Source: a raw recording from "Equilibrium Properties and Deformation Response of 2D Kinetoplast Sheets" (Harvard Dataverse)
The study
The authors film purified kinetoplasts (mitochondrial DNA of the trypanosomatid Crithidia fasciculata, a sheet of thousands of interlocked rings) one at a time in microchannels, at rest and when an electric field drives one into a constriction. The sample is cell-free: the object is neither a cell nor a vesicle.

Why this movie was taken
It is one of ten equilibrium recordings, made to document single sheets with no field. Grey is fluorescence of the DNA dye YOYO-1 (63x/1.4 oil objective). A PDMS channel 2 µm deep, its walls not visible, holds the sheet face-on to the camera. Loading voltage was off; no stimulus is recorded. There is one panel: 600 frames, 0.08 s apart, 0 to 47.92 s, the first 48 s of a 100 s recording. Each frame averages 4 raw frames (50 frames/s, the depositors' rate; no timestamps), so faster motion is blurred. Field 12.1 x 10.0 µm, 0.0432 µm per pixel after 4x enlargement (raw 0.173), lightly smoothed, fixed contrast, no registration or bleach correction. Temperature unknown. The recording was not chosen for an event and may be uneventful.

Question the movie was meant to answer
Without a field, do the sheet's position, orientation, outline and brightness pattern change over time, and if so how and how fast?

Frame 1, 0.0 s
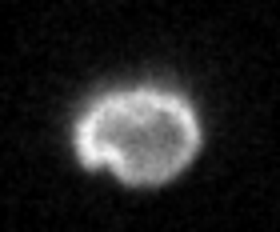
This object is mitochondrial DNA without its mitochondrion: a kinetoplast from Crithidia fasciculata, in which roughly 5,000 minicircles of about 2.5 kb and a few dozen maxicircles are linked like chainmail. In the living cell, proteins pack this network into a disc about 1 µm across [PMC7810991], and topoisomerases release and relink rings during replication. Purified, with no enzymes known to be present, the network should keep its linkage, so the rings can shift and bend only within the limits their neighbours set. Electrostatic and excluded-volume repulsion swell it, and thermal motion is the only expected driver. The recording asks how such a sheet drifts, turns and changes shape without a field.

Here the sheet lies open and roughly face-on, about 5.5 by 4.3 µm, far wider than in the cell. YOYO-1 shows more DNA in projection along the rim than across the interior. Other work finds more overlapping DNA at the periphery [PMC6029474] and a cup-like shape [PMC7810991]; either could produce this rim. The margin turns inward at one notch, where the signal is strongest, probably because the edge is folded or tilted there. Faint haze lies beyond the opposite margin, but other sheets in this dataset carry it on the same camera side whichever way they turn, so it is probably an imaging effect and not DNA loops. One frame cannot show whether the notch is lasting.

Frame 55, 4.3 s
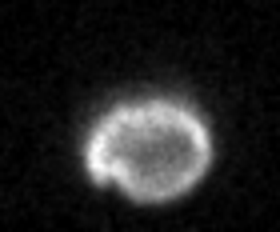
The sheet is wandering, rocking and flexing as one connected body. Its centre ends about 0.8 µm from where it began, a plausible distance for thermal motion of an object this size. The path is uneven: the sheet moves back and forth for about the first 2 s, and most of the net shift comes later. A brief run like this cannot rule out weak residual flow.

The notch persists and travels with the sheet on the same side, so it belongs to the network rather than to a passing ripple. The network also turns: it swings about 8° one way by 2.5 s, then about 17° back by 3.7 s, and the rest of the sheet turns with the notch. Torque from the solvent therefore appears to act on the whole linked body.

The notch's two lips flex as well: the indentation is shallower around 3.6 s and sharper again by 4.3 s, while the strongest YOYO-1 signal shifts between the inner fold and the neighbouring lobe. Rings there are probably tilting and overlapping differently, without any change in linkage.

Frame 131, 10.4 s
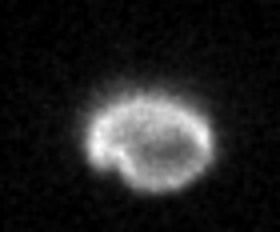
The sheet keeps jostling about a shape it does not lose, as expected for a linked, elastic network driven by heat. It wanders about 0.6 µm toward the notched side by 8.4 s, then recovers nearly all of that sideways shift by 10.4 s, ending 0.3 to 0.4 µm from where it was at 4.3 s. That reversal weakens the case for steady residual flow, though fluctuating flow remains possible.

The sheet also rocks in its own plane. It returns close to its starting orientation at 6 to 7 s, dips and recovers around 8 s, then turns about 12° between 8.5 and 10.4 s, with the notch and the rest of the network moving together. Its fold opens and tightens: YOYO-1 signal concentrates at the inner corner at 6.3 and 8.4 s, spreads at 7.4 s, and lines the inner lip at 10.4 s. The wide band along the margin opposite also broadens, narrows and broadens again. With DNA content presumably fixed, these changes over a second or two probably reflect tilting and overlap of a curved sheet. By 10.4 s the outline narrows slightly while the interior signal rises, which fits a curling or tilt that crowds more rings into each line of sight.

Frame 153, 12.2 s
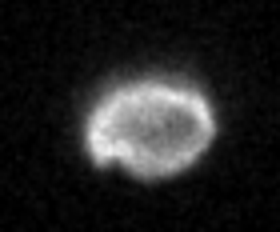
The sheet turns slightly as well as drifting, reversing its previous swing. Most of its net movement, about 0.5 µm toward the hazy margin, comes after 11.0 s, with only small sideways jostling. The notch shifts by roughly 10° around the centre, and the strong-signal arc at the far end and the low-signal interior patch shift in the same sense. Together they favour in-plane rotation of the whole network over local bending. Both movements are plausible for thermal motion of a micrometre-sized sheet; one such excursion cannot exclude weak flow.

The fold keeps changing without disappearing. YOYO-1 signal gathers at its inner corner at 11.6 s, then spreads by 12.2 s, while the notch stays about 0.3 µm deep. The two lips have probably tilted relative to each other, changing how many rings overlap along the viewing direction without unfolding the margin. The notch's persistence suggests a preferred curvature in this part of the network, which its linkages may set.

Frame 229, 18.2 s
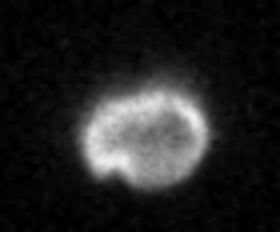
The sheet's wandering and turning both change direction, which fits thermal jostling better than steady flow. Its centre goes on slightly toward the hazy margin until about 14 s, then falls back unevenly. By 18.2 s it lies about 0.4 µm from its 12.2 s position, and most of that step comes in the final second.

The sheet makes a large swing and return. It turns about 15° one way by 14.6 s, then roughly 20° back by 17.3 s; the notch and the rest of the network follow the same course, so this is rotation of the whole linked body.

The sheet also narrows briefly. Around 16.3 s its projected area is about 4% smaller than at 14 s, and YOYO-1 signal in the interior is at its strongest so far, with a total that hardly changes. The same DNA is probably crowded into a smaller projection as the sheet curls or tilts. YOYO-1 also concentrates at the inner corner of the fold from 15 to 17 s. The hazy margin is slightly dented or flattened at about 16.2 s and again from 17.8 to 18.2 s, probably through the same bending. The notch's survival through all this supports a curvature held by the linked network.

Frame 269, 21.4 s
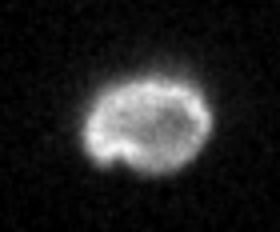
The sheet keeps exploring shapes around the same form, and its elastic recovery is now visible. The flattened, slightly dented hazy margin of 18.2 s has bulged out again by 18.8 s and stays rounded, so that flattening was a passing bend. Probably the stretched and crowded linkages, together with repulsion between rings, pushed the margin back while solvent drag limited the speed.

The whole network also moves back about 0.5 µm toward the hazy margin, roughly undoing its previous step. It does so unevenly, with a partial retreat around 20.4 s and much of the gain in the last second, as random thermal motion would. The notch keeps its bearing, so there is no clear whole-sheet rotation.

At the fold, YOYO-1 signal gathers at the inner corner at 19.3 s, spreads by 20.4 s, peaks there again at 20.9 s, then arches along the inner lip. Such quick, reversible changes favour varying tilt and overlap over DNA gain or loss.

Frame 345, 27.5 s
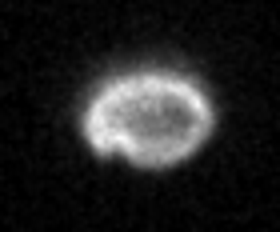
The sheet keeps rocking about the same shape, and its motion still reverses as thermal jostling should. Its centre retreats about 0.3 µm from the hazy margin by 23.4 s, then moves back some 0.6 µm by 26.5 s, with a sideways step of about 0.3 µm in the last second of that return. The net shift is only 0.2 to 0.3 µm.

Its orientation rocks with it. The network turns about 10° and back between 21.4 and 23.3 s, peaking near 22.2 s, then drifts out by a similar amount by about 26 s and returns by 27.5 s. The rest of the sheet follows the notch in both swings, so turning of the whole body explains most of the change; small local bends may add to it.

The hazy margin nearest the notched end flattens slightly around 24.5 to 25 s and is rounded by 27.5 s. Such brief bends come and go within about a second, as expected of an elastic network shaken by heat.

By 27.5 s the notch is shallower and broader, and YOYO-1 marks a more continuous rim around a weaker interior. A cup-like sheet whose walls tilt closer to the viewing direction would give this, though a focus change could contribute.

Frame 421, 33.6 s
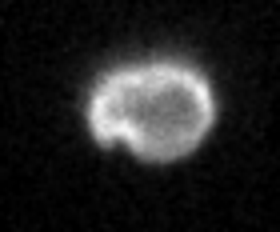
The sheet turns clearly as one body: it rotates one way, then back. By 29.5 s the notch and the rest of the network have both swung about 13° around the centre in the same sense. Both reverse by roughly 15° up to 32.6 s, fastest between about 31 and 32 s, then partly return by 33.6 s. This close match favours whole-network rotation over local bending, and the near-zero net turn suits random thermal torque better than steady swirling flow.

The centre first shifts about 0.5 µm toward the notched end by 31.0 s, then jumps about 0.7 µm the other way by 32.6 s.

The sheet also spreads and draws in. Near 29.7 s its projected area is about 5% larger than at 27.5 s and YOYO-1 signal in the interior is weak; by 31.3 to 31.6 s the area is back and the interior signal has recovered. The total signal hardly changes, so a cup-like sheet probably opened flatter and then curled again. The notch opens into a shallow step during the spread and is a distinct indentation again by 32.6 s, while YOYO-1 stays strong along its inner fold. This repeated recovery again points to a curvature stored in the linkages.

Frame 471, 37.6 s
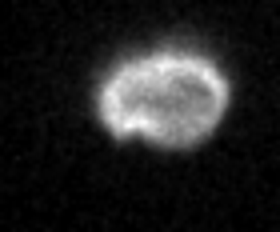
The sheet keeps wandering as one body and takes one of its larger steps, ending about 0.7 µm from its 33.6 s position. It first drifts about 0.3 µm toward the end opposite the notched lobe by 35.0 s, then moves some 0.6 to 0.7 µm toward the hazy margin after 35.6 s, fastest around 36.2 to 37.0 s. This pace is still plausible for thermal motion, though a fluctuating flow could add to it.

The network rocks with smaller turns: about 6° one way by 34.5 s, roughly 10° back by 36.0 s, then another brief reversal before 37.6 s. The notch and the rest of the sheet move together, so this is mainly rotation of the whole body, leaving a net turn of only about 5°.

The fold keeps working: YOYO-1 signal lines its inner lip at 36.2 s and gathers into a strong patch at 37.0 s, when the notch is shallowest, then spreads as the notch deepens again by 37.6 s. Rings at the inner corner are probably most overlapped when the lips tilt toward each other. The interior is also uneven at 36.2 and 37.6 s, with stronger signal between weaker patches, so the sheet's face may undulate as well as its rim, shifting overlap without changing linkage.

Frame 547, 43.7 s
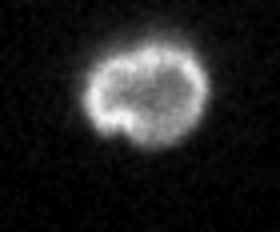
The sheet keeps wandering, turning and bending as one linked body, and its drive still looks thermal. It jumps about 0.6 µm toward the hazy margin by 39.0 s, gives nearly all of that back by 40.6 s, then moves partway out again. A slower sideways drift toward the notched end, mostly after 39.6 s, leaves a net shift of about 0.7 µm. Weak flow could contribute to that part.

The notch, the interior patch and the rest of the sheet turn together by roughly 10° by 38.3 s. They swing most of the way back by 40.2 s, out again by 41 s, and back by 41.7 s, so the whole network rocks twice in about 4 s.

The notched lobe also changes. Its YOYO-1 signal is fairly even at 38.6 and 39.6 s, but from 41.7 s it shows a rim around a weaker interior, while a shallow dent forms in the hazy margin across from the notch. Probably this end tilts or opens, spreading overlapping rings, though refocusing could contribute. The sheet ends slightly rounder, about 5.6 by 4.4 µm, with the fold intact.

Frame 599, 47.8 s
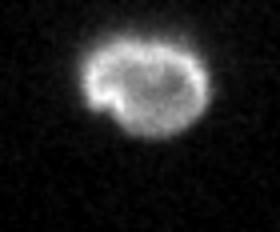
The network makes one of its larger turns and holds it to the end. The notch swings about 18 to 20° around the centre, mostly between 45 and 46.5 s, and the rest of the sheet turns by the same amount. That agreement fits rotation of the whole linked body. Random thermal torque could do this, as in the earlier reversals. The centre strays about 0.3 µm toward the notched end by 46.5 s, returns, and finishes about 0.3 to 0.4 µm nearer the hazy side.

Just before the turn the sheet spreads. Near 44.5 s its projected area is the largest of the recording, and YOYO-1 signal in its interior is nearly at its weakest; by 46.2 s it has drawn in about 4% and the interior signal has risen. A cup-like sheet probably opened flatter, then curled again. The dent in the hazy margin rounds out by 45.8 s, another elastic recovery. At the fold, YOYO-1 signal gathers at the inner corner at 44.4 s, then lines both sides of a more open, step-like notch. A slight extension of rim signal into the interior near 47.1 s is close to the noise, perhaps a passing undulation.

Over 48 s, position, orientation and overlap vary within seconds, while the fold endures, probably held by the linkages.

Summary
The kinetoplast behaves as a soft, elastic sheet of linked DNA rings. Ring repulsion and the linkages probably give it a preferred curved form, heat shakes it, and solvent drag slows its motion. No enzyme activity or relinking is needed to explain anything seen.

From the start the sheet wandered and rocked: it swung about 17° between 2.5 and 3.7 s, about 12° between 8.5 and 10.4 s, and about 15° one way then 20° back between 12.2 and 17.3 s. A flattened margin at 18.2 s recovered by 18.8 s. From 27.5 to 33.6 s the network again rotated one way and back. Larger steps followed between 35 and 40 s, and a turn of about 18 to 20° by 46.5 s lasted to the end. The notch and the rest of the sheet turned together almost exactly, so these are rotations of one body. The sheet also spread and drew in by a few per cent, with weaker interior YOYO-1 signal when it was larger (29.7 and 44.5 s) and stronger when it was smaller (16.3 s), as a curved sheet that opens and curls would show. The notch, strong rim and weaker interior lasted throughout, and the sheet finished about 2.2 µm from its start, toward the hazy margin.

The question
Yes, all four properties change. Position wanders like diffusion: mean squared displacement grows nearly in proportion to time from 0.5 to 20 s, at about 0.018 µm²/s. The net 2.2 µm is mostly along one axis, about 1.6 times the typical distance this rate predicts there in 48 s, so weak flow is not needed but not excluded; two of three other sheets examined also moved toward the same camera side. Orientation rocks by about 6° over 1 s and in swings of 10 to 20°, all within about 33°. The outline dents and recovers within about 1 s, and projected area varies by about 1% (standard deviation), losing its memory in about 1 s. The brightness pattern follows: interior signal falls as the sheet widens, and fold signal changes within 1 to 2 s. Total signal does not fall, so bleaching or DNA loss does not explain the changes. Frame averaging hides faster motion, and one sheet gives only rough rates.

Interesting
1. The notch stays at one site on the network through every flexing. It could be a built-in curvature, a gap in the dense border, or damage from purification. Other work places maxicircles preferentially at the periphery, and its simulations suggest they can make the sheet buckle [PMC12604670]; whether they shape this notch is a guess. I am confident that it persists, not of its cause. Imaging the same sheet in 3D, then by AFM or electron microscopy, could separate these; comparing sheets from synchronized cells would test a link to replication.

2. Orientation stays within about 33° although the centre travels 2 µm. Over 1 s this sheet turns about as much as three others filmed the same way, but over 20 s it has turned only about 9° (root mean square) against 27 to 49° or more for them. Free turning at its own 1 s rate would stay this confined only about 1% of the time. Something may restore its orientation, such as wall contact, although its centre diffuses as freely as the others do. Chance among a few sheets is a real alternative, and my confidence is moderate to low. Angular displacement over the full 100 s, across ten sheets and several channel depths, would test it.

3. The sheet breathes: area and interior signal change in opposite directions (correlation about -0.7) while total signal barely varies. This suggests a cup that opens and curls, though tilt or focus could mimic part of it. My confidence is moderate. Confocal stacks fast enough to follow a second-long cycle would decide. The haze on one margin should not be read as loops or a lasting tilt: all four sheets show it on the same camera side even when they turn, so it is probably optical.

